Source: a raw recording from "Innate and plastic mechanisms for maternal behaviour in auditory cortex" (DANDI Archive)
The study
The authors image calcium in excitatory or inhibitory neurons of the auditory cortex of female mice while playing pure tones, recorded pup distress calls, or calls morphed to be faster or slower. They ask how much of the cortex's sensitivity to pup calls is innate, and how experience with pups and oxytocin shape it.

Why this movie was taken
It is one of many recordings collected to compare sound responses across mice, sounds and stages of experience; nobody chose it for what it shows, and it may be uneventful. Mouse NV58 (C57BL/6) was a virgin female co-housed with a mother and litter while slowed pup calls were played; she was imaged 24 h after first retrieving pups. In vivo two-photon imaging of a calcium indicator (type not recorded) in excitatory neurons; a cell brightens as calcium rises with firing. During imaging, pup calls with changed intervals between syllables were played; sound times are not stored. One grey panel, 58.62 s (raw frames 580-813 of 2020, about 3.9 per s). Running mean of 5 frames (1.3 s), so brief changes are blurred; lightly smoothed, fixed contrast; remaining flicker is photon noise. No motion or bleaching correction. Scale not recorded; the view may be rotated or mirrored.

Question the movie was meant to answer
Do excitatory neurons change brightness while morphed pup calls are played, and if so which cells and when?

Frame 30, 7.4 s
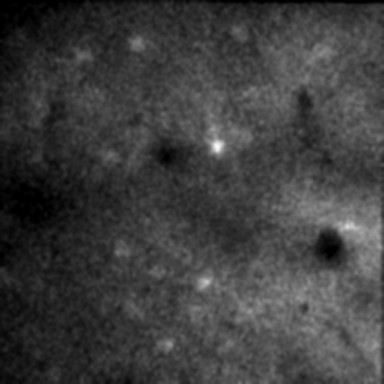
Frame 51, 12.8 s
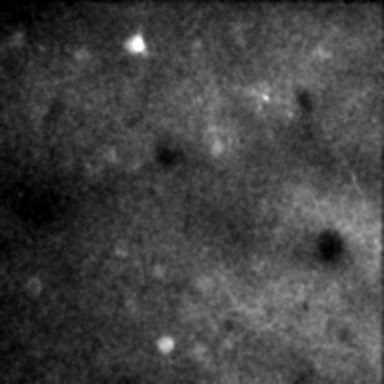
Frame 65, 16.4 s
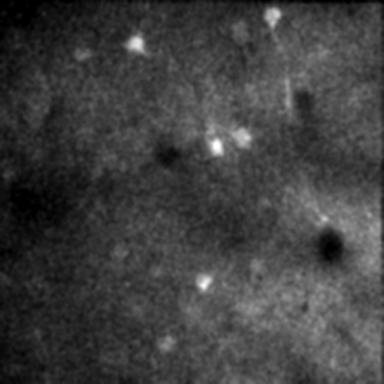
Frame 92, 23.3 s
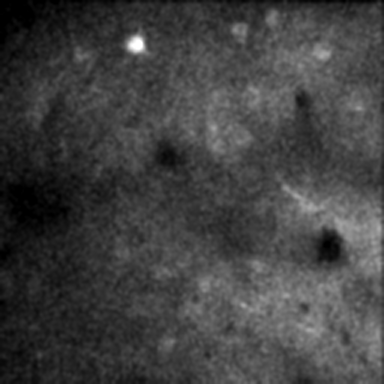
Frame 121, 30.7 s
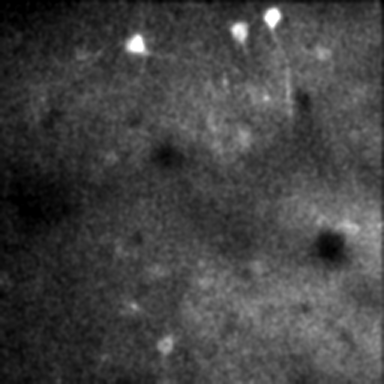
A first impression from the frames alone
Near-side pair is active about every 10 s. In the frames, one or both of these cells are bright near 7, 16, 27, 37 and 48 s, with a faint rise near 56 s. The spacing is roughly 9 to 12 s, although the leading cell changes and an extra bout near 32 s breaks the pattern. No other part of the field shows such regular timing. Inference: this could follow a fixed interval between sounds, which would be the best indirect sign of call responses here. It could also be infra-slow cortical or arousal fluctuation, which is known near 0.1 Hz, as is vasomotion of nearby vessels. Five or six bouts are too few to prove a rhythm.

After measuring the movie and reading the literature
Two neighbouring neurons flash roughly every ten seconds
Two neighbouring nerve cells in one mouse's hearing cortex lit up about every ten seconds in one minute of film, which could be weak responses to regularly timed calls, but the sound times are missing, the rhythm did not repeat in full in a second film, and chance is not ruled out.

The two somata beside the small vessel really are active in repeated bouts. Their calcium transients are far above noise and confined to the cell bodies. They start near 5.5-6, 15.5-16, 26, 31, 36.5 and 47.5 s. Five of six bouts are about 10 s apart (10.4 +/- 0.5 s); the 31 s bout is half a cycle off and the claimed 56 s rise is marginal. The cells are not a coupled pair: their traces are uncorrelated.

The test that would settle the cause cannot be run. Sound times are not stored, and only 230 of 2020 frames are available. The full rhythm also did not repeat in any of the five other movies, though only one shows the same cells.

What can be tested points both ways. With the period left free, random bouts look this regular 42% of the time; at a fixed 40 frames, 2%. Forty frames has an outside motive: three recording lengths are 40n+20, hinting at 10.24 s trials, although a fourth, of 830 frames, does not fit. On that inferred clock at least one cell rises in 5 of 5 windows in the main movie and in 3 of 5 in rec_15981142, and no other start phase does better. But each cell alone rises in only 2 of 5 windows there, the bouts come later in the cycle, and the clearest belongs to a burst of many cells. Corrected over all cell pairs the locking gives p of about 0.02 with loose event thresholds, and 0.37 and 0.72 with stricter ones. Strong events across cells are not locked in any of six movies; that test would usually miss locking of a quarter of events or fewer.

Processing does not explain the spacing: the five-frame average blurs onsets but does not create a 10 s rhythm. Choice of cells and of a one-minute excerpt could flatter a chance run. Vessel size, image motion and field brightness do not follow the pair. A slow arousal rhythm stays possible, since cortical neurons do follow such states (PMC6458908).

My judgement is unreliable trial-timed responses 45%, chance with selection 40%, slow intrinsic fluctuation 14%. Only timing in two cells of one mouse is seen; the link to sound is inferred. Unreliable sound-evoked activity is ordinary in mouse auditory cortex (PMC8354639). The source paper could not be read. Folding all raw frames on true sound times would decide it.

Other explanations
1. Chance spacing of sporadic transients, noticed because it looked regular: about 40%. For: six bouts with one off beat; free-period p = 0.42; rank falls with stricter thresholds; A and B uncorrelated; the cells and clip were selected. Against: 8 of 10 inferred windows and near agreement of phase between two recordings.
2. Intrinsic infra-slow or arousal fluctuation near 0.1 Hz: about 14%. For: single cortical neurons fluctuate on this scale and follow arousal (PMC6458908); a many-cell burst in rec_15981142. Against: main whole-field brightness has no special power at 40 frames (26th percentile of tested periods) and most cells do not follow. Pupil and movement are unavailable, so not excluded. In rec_15981142 whole-field power at 40 frames was at the 95th percentile, and in NV77 at the 94th, which suits either a shared sound or a shared slow state.
3. Vasomotion, motion or focus artefact: about 1%. Vessel-area correlation with the pair is 0.07 and 0.08 at zero lag (largest over lags -0.21 and -0.28); the strongest vessel frequencies are 0.15 and 0.14 Hz; motion correlation 0.14-0.21. Focus was not measured separately, but transients are confined to single somata with fast rise and slow decay.

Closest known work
Nearest opened: PMC8354639 (passages read), two-photon imaging of excitatory neurons in mouse A1, where only 16 of 371 neurons had events on at least half of the trials. Same: sparse, unreliable activity of single cells under repeated sounds. Differs: tones, known sound times. What is left as new is only this example pair with inferred trial timing; no new principle.
PMC2214813 (passages read): sounds strongly drive under 5% of neurons at any instant in awake rat auditory cortex; different species and method.
PMC6458908 (passages read): infra-slow single-neuron firing tied to arousal in mouse prefrontal cortex; supports the slow-state rival, different area.
PMC8387235 (passages read): virgin auditory cortex responses to pup calls grow during co-housing; units and photometry, not these recordings.
PMC7677212 (source; could not be opened): abstract concerns responses to morphed calls, not this pair or timing.
PMC8853659 and PMC11023696 (openings only): arousal coupling and vasomotion; leads, not tests.

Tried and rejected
- Vessel diameter or motion as driver: rejected at zero lag.
- Whole-field 10 s rhythm: absent in the main movie (26th percentile); 95th percentile in rec_15981142 and 94th in NV77, not significant as a set.
- Population locking at 40 or 20 frames: nothing consistent over six movies; NV57 at 20 frames gave p = 0.03 uncorrected. Power is low for sparse locking.
- A 20.5-frame period fits pair events better (R 0.93) because it absorbs the 31 s bout; post hoc, so not adopted, but not excluded as a 5 s sound interval.
- Running mean as the source of the rhythm: rejected.
- Full 2020-frame test, pupil, movement and real sound times: not available.

